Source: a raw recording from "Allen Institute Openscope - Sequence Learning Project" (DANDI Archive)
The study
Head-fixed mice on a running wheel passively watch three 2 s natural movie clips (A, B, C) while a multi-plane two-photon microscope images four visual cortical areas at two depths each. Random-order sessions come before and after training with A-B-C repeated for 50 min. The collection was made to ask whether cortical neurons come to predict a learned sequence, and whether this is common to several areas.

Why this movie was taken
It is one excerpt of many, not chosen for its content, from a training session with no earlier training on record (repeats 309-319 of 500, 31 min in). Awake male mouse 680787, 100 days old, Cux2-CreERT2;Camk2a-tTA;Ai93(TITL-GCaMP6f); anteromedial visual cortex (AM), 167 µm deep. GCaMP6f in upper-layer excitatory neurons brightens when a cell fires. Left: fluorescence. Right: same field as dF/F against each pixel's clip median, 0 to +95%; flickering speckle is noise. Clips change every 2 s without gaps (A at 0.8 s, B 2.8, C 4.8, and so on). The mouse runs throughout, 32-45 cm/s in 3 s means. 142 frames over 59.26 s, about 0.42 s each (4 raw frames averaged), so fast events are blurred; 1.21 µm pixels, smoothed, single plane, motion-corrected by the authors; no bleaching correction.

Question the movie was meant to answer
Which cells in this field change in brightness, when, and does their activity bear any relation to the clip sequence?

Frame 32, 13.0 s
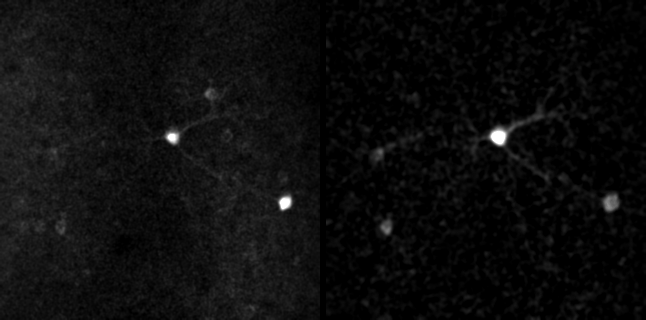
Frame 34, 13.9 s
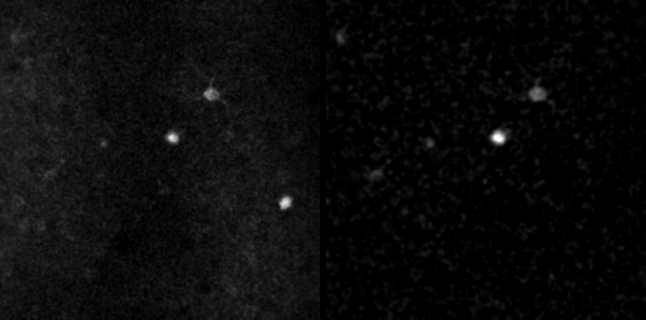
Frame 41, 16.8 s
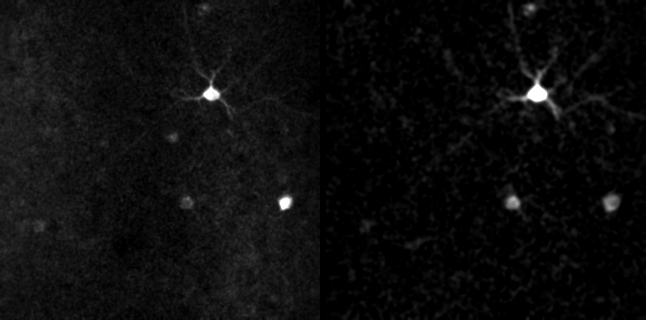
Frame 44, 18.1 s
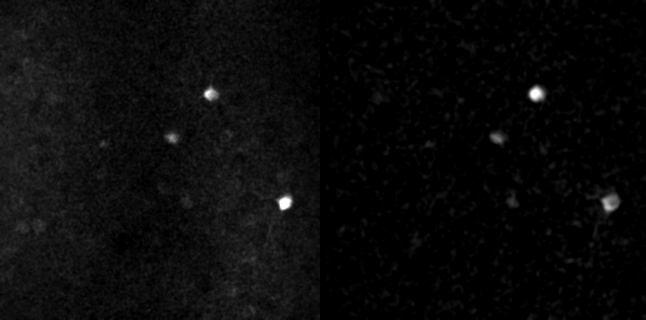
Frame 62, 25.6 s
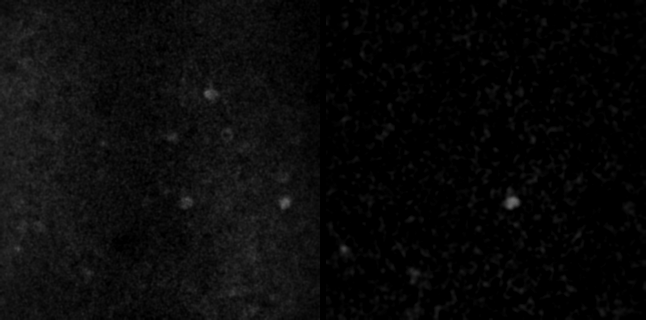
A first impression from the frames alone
The neuropil may brighten slightly across the field in the frames when single cells burst. In the sampled frames, the dF/F background far from any active cell looks fuller at 13.0, 16.8, 35.3, 39.5, 45.4 and 57.6 s than at 13.4, 18.1, 31.9, 38.7, 43.7, 50.4 and 55.5 s. The display cuts off at 0%, so a small positive shift of the whole tissue would show as more surviving speckle. Several fuller frames are those in which a pyramidal cell fills its dendrites. The notes found no field-wide synchronous event among somata, but axons and dendrites in the neuropil could carry a weak shared drive on which strong bursts ride. This is a judgement by eye of noise density in selected frames. Uniform gain change, focus shift or light spread from bright cells could also produce it.

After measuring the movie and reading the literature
Field-wide brightening follows movie clips, not bursts
The whole field does brighten by up to about 2% in the frames the first reader named, but this flicker mostly follows the start of each movie clip and, in this movie, is as strong in dark vessel shadows as in bright tissue, as stray screen light would be; at dendritic bursts, tissue far from all three bursting cells is above its usual level in only 16 of 31 events.

What could not be tested comes first: there is no shutter-closed frame, unlabelled region, known dark level or monitor trace, so the cause below is inferred.

The first reader suspected that tissue between cells brightens when single pyramidal cells burst. The brightening is real: in a mask free of active cells all thirteen named frames sort as described, and independent pixel halves agree at r=0.998. In-plane motion does not explain it.

Its timing follows the stimulus. The field rises after 26 of 29 clip onsets, and all of the 14 brightest frames fall within 1.05 s of one, where 52% of frames lie. A held-out clip template explains about 40% of variance. Five of the six fuller frames still exceed that template, so it is not the whole account.

Is this neuropil answering the movie? Signal carried by the indicator should be larger where there is more indicator. The unlocked fluctuations behave so, with gain rising from 0.6 to 1.5 between vessel shadow and bright tissue; the clip-locked part stays at 0.92-1.07 over the same nine brightness bins. The waveform recurs in other mice in LM and PM (r 0.82, 0.91), flat again in the LM movie. Screen light in the detector fits best, at about 55-60%. Several measurements count against it. A patch-specific clip pattern repeats across cycles. In three of five other movies, including the same mouse later, the locked part scales with tissue. A second test blind to uniform offsets agreed with stray light, but an injected response showed that it has little power.

The burst-linked part is mainly local. At dendritic onsets, tissue 24-55 px away rises 8-11 raw units in all three cells, against 1-3 expected from clip phase. Beyond 130 px the central and upper cells keep a rise (p about 0.016 each, overlapping events) and the right cell has none; far from all three, 16 of 31 events exceed the template (p=0.25). Thirty-eight somatic onsets give p=0.82, and 121 ROI onsets give a residual falling from 4.0 to 0.4 raw (p=0.08 at the far end). Own fine arbor plus nearby neuropil fits. Weak shared drive is not excluded: onset counts correlate with the residual (r 0.36), and four of five other movies keep a distant rise.

Processing matters. Four-frame averaging blurs onsets, so latency cannot separate light from calcium. The dF/F floor at zero exaggerates the effect to the eye, but the raw panel has it too. Smoothing cannot make a 2 s rhythm. One 59 s excerpt allows only ten cycles.

Coherent visual neuropil is known (PMC5519560), as is stimulus-light contamination (PMC9041195). What remains is a caution: field averages in this movie may look clip-tuned for a non-neural reason.

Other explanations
Clip-onset response of AM neuropil as main cause of the locked part (about 35-40%). For: visually driven neuropil is known; patch-specific pattern; brightness scaling in 3 of 5 other movies. Against: flat scaling here.
Weak shared drive with bursts, the first reader's idea, as a field-wide effect here (about 20%). For: far-field rise at dendritic onsets of two of three cells (p=0.017, 0.016); ROI onset count correlates with residual level (r 0.36) and with the offset-blind residual (r 0.24, p=0.008); 4 of 5 other movies rise beyond 130 px. Against: 16 of 31 events far from all three cells, p=0.25; p=0.82 at 38 somatic onsets; p=0.08 at 121 ROI onsets. P values are uncorrected for the many comparisons.
Laser power or gain change (<5% for the locked part): should scale with brightness and not follow clips.
Motion or focus: in-plane shift too small; axial motion untestable in one plane and may feed the unlocked part.
Light spread from bright somata: may contribute near cells, cannot make a clip-locked field offset.
Running: only 3 s means given; not tested.

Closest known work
Nearest: PMC5519560 (opened), visually driven neuropil in mouse V1, coherent over 200 µm with slow decay and more reliable than cells. Same: coherent field-wide background following a stimulus. Differs: gratings, V1, OGB and GCaMP6s, quiet animals. Left over here: that the clip-locked part of this AM movie does not scale with tissue brightness, a caution about the data rather than new biology.
PMC9041195 (opened), LED Zappelin': says stimulation light can interfere with fluorescence detection and cause image artefacts. Same mechanism as proposed; different stimulator and rig.
PMC10192216 (opened), OpenScope data from the same mouse line: neuropil-subtracted traces; a uniform offset should largely cancel (inference).
PMC12803279 (opened), sequence context in V1: no neuropil passage returned.
PMC7224697 (not opened, abstract), population coupling in Allen data: related to the shared-drive idea, cell based.

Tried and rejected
Raw rotation test at pooled dendritic onsets favoured the finding (1.9 raw, p=0.007); against frames of equal clip phase p=0.04 with the whole mask and p=0.25 far from all three cells.
Brightness scaling of the total signal looked gain-like because locked and unlocked parts were mixed; split in a check.
B-evoked rise against baseline was flat but too noisy alone in this movie (slope -0.0055±0.0085).
Vessel shadows are 44-58% clipped to black; gains were corrected for this in a check.
ROI count against level (0.45) was recomputed with local surround subtraction (0.28).
The offset-blind slope test was checked by injection and found weak.

